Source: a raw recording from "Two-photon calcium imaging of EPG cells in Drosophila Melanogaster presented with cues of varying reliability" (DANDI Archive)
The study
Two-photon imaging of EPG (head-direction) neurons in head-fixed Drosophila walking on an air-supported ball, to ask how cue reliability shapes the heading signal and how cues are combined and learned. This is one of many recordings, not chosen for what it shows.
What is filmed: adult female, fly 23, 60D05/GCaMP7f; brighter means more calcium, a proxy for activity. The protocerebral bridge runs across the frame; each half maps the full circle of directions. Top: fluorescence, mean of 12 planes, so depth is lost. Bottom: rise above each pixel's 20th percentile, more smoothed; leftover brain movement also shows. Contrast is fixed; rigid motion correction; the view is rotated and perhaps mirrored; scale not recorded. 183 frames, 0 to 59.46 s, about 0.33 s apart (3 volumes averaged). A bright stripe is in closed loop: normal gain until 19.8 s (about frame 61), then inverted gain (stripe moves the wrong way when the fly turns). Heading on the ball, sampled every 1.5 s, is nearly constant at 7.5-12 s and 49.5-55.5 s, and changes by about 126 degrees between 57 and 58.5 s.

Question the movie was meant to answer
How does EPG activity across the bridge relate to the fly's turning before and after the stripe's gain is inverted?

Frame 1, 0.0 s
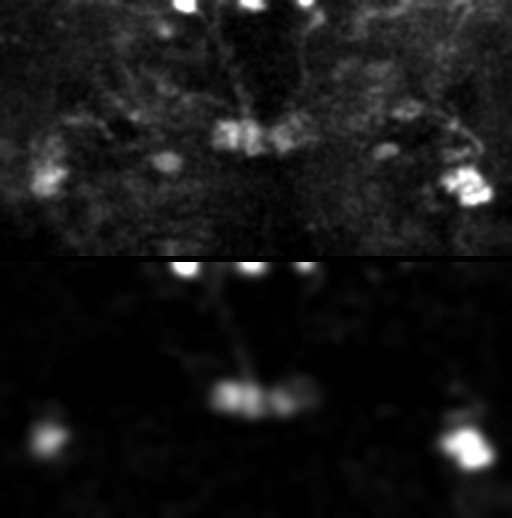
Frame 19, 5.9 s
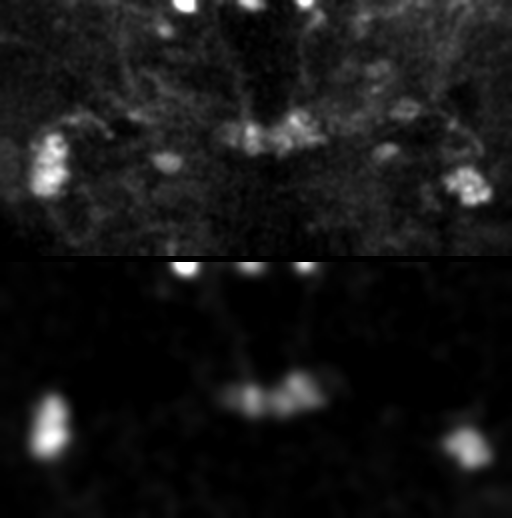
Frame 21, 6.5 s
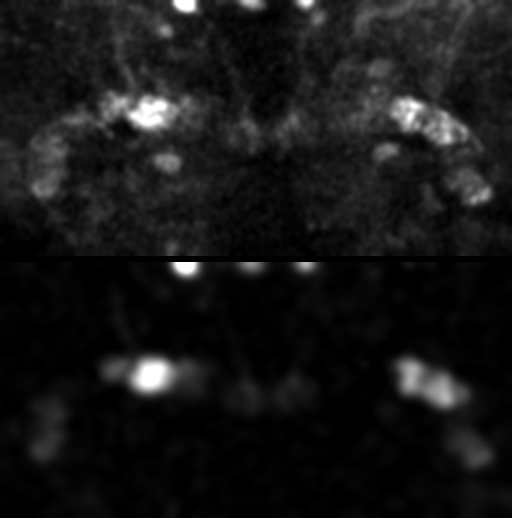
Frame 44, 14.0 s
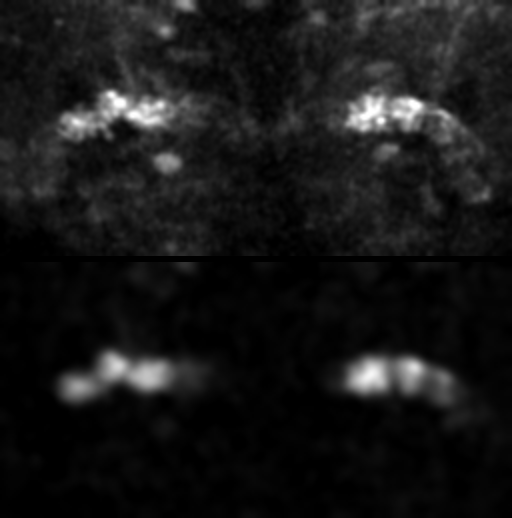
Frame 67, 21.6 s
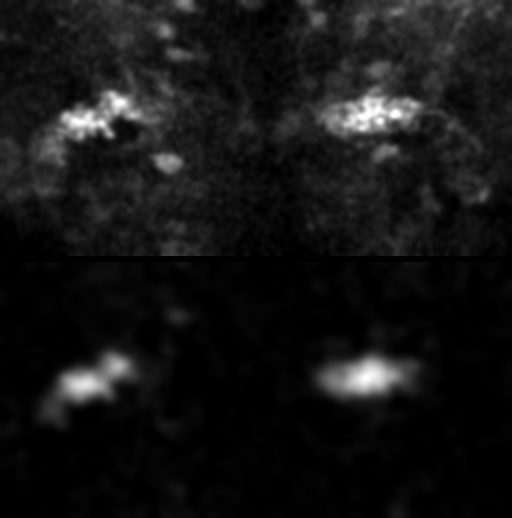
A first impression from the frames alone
The supposedly reversed bump-heading sign may already be present before the gain inverts. The notes credit the reversed stripe for the 21-42 s direction. Yet at normal gain heading falls about 50 degrees by 4.5 s while the bump goes outward in the first half (about 65 by 3.9 s), then rises about 75 by 6.0 s while the bump goes back about 70. Heading falls 63 degrees at 18-19.5 s and the bump again goes outward. All three have the later sign; only the large 6.0-7.5 s step opposes it. If heading changed little between 24 and 25.5 s, headings near 18 and 21 s would also fit the later map. Either this fly's view is mirrored relative to the others, so self-motion led at 21-42 s as in most other flies, or the fly already held an inverted mapping, or small turns are undersampled. This directly challenges the main conclusion.

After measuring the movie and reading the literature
Compass reversal comes with the reversed stripe, not before
In this one fly the compass signal followed turning in the usual direction, as in five other flies, until about the time the visual stripe was reversed, and the apparent earlier reversal comes mostly from comparing a fast brain signal with heading sampled only every 1.5 seconds.

First, what could not be run: full-rate heading, stripe position, the exact switch clock and this fly's darkness block are not available. The sign change below is seen; its cause is inferred.

The fly's compass neurons form a bump of activity that shifts along the protocerebral bridge as the fly turns. The first reader suggested that in fly 23 the bump already ran the reversed way before the stripe's gain was inverted, implying a mirrored view or an already inverted map.

The bump movements are real: five read-outs, including each half of the bridge alone, agree, and residual motion is under a pixel. The pairing with turning mostly fails. Of three claimed reversed events, one has the ordinary sign at matched times (3-4.5 s), one cannot be signed because its bump change runs from +51 through 0 to -117 degrees over lags of -0.66 to +0.66 s (4.5-6 s), and one is truly reversed (18-19.5 s) but ends 0.3 s before the nominal switch. At 12-16.5 s, which the reader passed over, the sign is ordinary.

Taken as a map, bump position fits the ordinary sign over the normal block, 0.83 against 0.34, and 0.92 against 0.23 up to 16.5 s; over 21-42 s this exchanges to 0.23 against 0.93. With other flies' headings as surrogates p is 0.031, 0.014 and below 1/125. These last two windows were chosen after looking. Against this, a circular-shift test of the full normal block gives only 0.08, the whole period 21-57 s gives 0.107, step correlations are weak, and one continuous stripe map over the clip fits poorly, 0.28.

All six of six flies favour the same image sign at normal gain, in 48 of 51 overlapping windows, though fly 18 ties over its whole block. A mirrored view is therefore not needed, and could not change within a clip. Under inverted gain, three of six flies show the reversed sign, fly 21 weakly. I claim the reversal for fly 23 only.

One detail stays open. The ordinary and reversed maps cross near heading 119 degrees, passed at about 18.3 s when the bump turns round; heading at the nominal 19.8 s was about 65. A 1-2 s timing offset or a bump slip of about 100 degrees would each explain the last step.

The source paper already describes flies whose bump follows the inverted stripe, so a right turn registers as left. The challenge to that reading rests mainly on sparse heading samples, and nothing new is established.

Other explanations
(a) Mirrored view, so self-motion led at 21-42 s: about 0.03. Against: 6 of 6 flies have the same normal-gain image sign; mirroring cannot make the sign change within one clip. Not run: raw orientation metadata (none in the record).
(b) Inverted mapping already held well before the switch: about 0.04. For: 1 of 3 events; the whole-clip opposite-of-heading fit (0.48). Against: 3 of 3 pre-switch 12-sample windows ordinary; 0.92/0.23 over 0-16.5 s. Methods place this 200 s normal block before the 800 s inverted one; other sessions of this fly unchecked.
(c) Inversion effective 1-2 s before the nominal 19.8 s, by clock offset: about 0.4, a sub-case of the main explanation. For: the two maps cross at 119 deg (modulo 180; bootstrap 110-128 at lag 0.33, 114-123 across lags), a heading passed near 18.3 s by interpolation, against about 65 at 19.8 s; fit 0.92 for a switch at 18.3 s, 0.54 at 19.8 s; the bump turns round at frame 57, 18.3 s. Against: any switch at 15-18.6 s fits as well, 22-23 s gives 0.82, fly 24 does not constrain timing, fly 28 gives no usable optimum.
(d) A bump offset slip of about 100 deg at the switch: about 0.3, also compatible with the main explanation; not separable from (c).
(e) No stable map in either block, with the contrast coming from few samples: about 0.1. For: shift p 0.08, surrogate p 0.107 over 21-57 s. Against: surrogate p 0.014 and below 1/125 in the better windows.
(f) Motion or extraction artefact in the bump: under 0.02.

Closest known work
PMC12321575 (opened, in passages) is the nearest: same dataset and protocol. Same: under inverted gain the bump can follow the stripe and run against the fly's turning (Fig. 6c text and caption). Differs: it summarises minutes, not the seconds around the switch. What is left as new: nothing established; only the unresolved 18-19.5 s step.
PMC9729112 (search abstract only, not opened): dopamine-gated head-direction plasticity in the fly.
PMC9286743 (search abstract only, not opened): learned path integration in a ring-attractor model.
PMC5440168 (search abstract only, not opened): angular-velocity integration in the fly heading circuit.

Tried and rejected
Step-wise correlation in the main movie was too weak to use (-0.25, p 0.37 before; +0.14, p 0.49 after, lag 0.33). A continuous-stripe model over the whole clip failed in fly 23 (0.28, p 0.36) and in fly 18 was beaten by its opposite (0.45 vs 0.62). Circular-shift tests of the sign difference in normal-gain blocks were mixed: p 0.08 (fly 23), 0.31 (24), 0.23 (28), 0.00 (27), 0.00 (21), 1.00 (18), so I relied on surrogate headings and window counts. A switch-time scan in flies 24 and 28 gave no usable optimum. Counts of wrong-sign steps at normal gain depend on lag: 2/11 and 0/11 in fly 28, 1/12 and 0/12 in fly 21, 1/16 and 3/16 in fly 18, 2/4 and 3/4 in fly 24 at lags 0 and 0.33. Motion and saturation (0.08% of pixels) do not explain the bump moves.
Data handling: plane averaging loses depth but cannot reverse left-right motion along the bridge. Averaging 3 volumes (0.33 s) blurs sub-second bump moves. The heading excerpt at 1.5 s can produce false step signs, and is the likely source of the claim. The 60 s clip limits the pre-switch record to 14 samples.

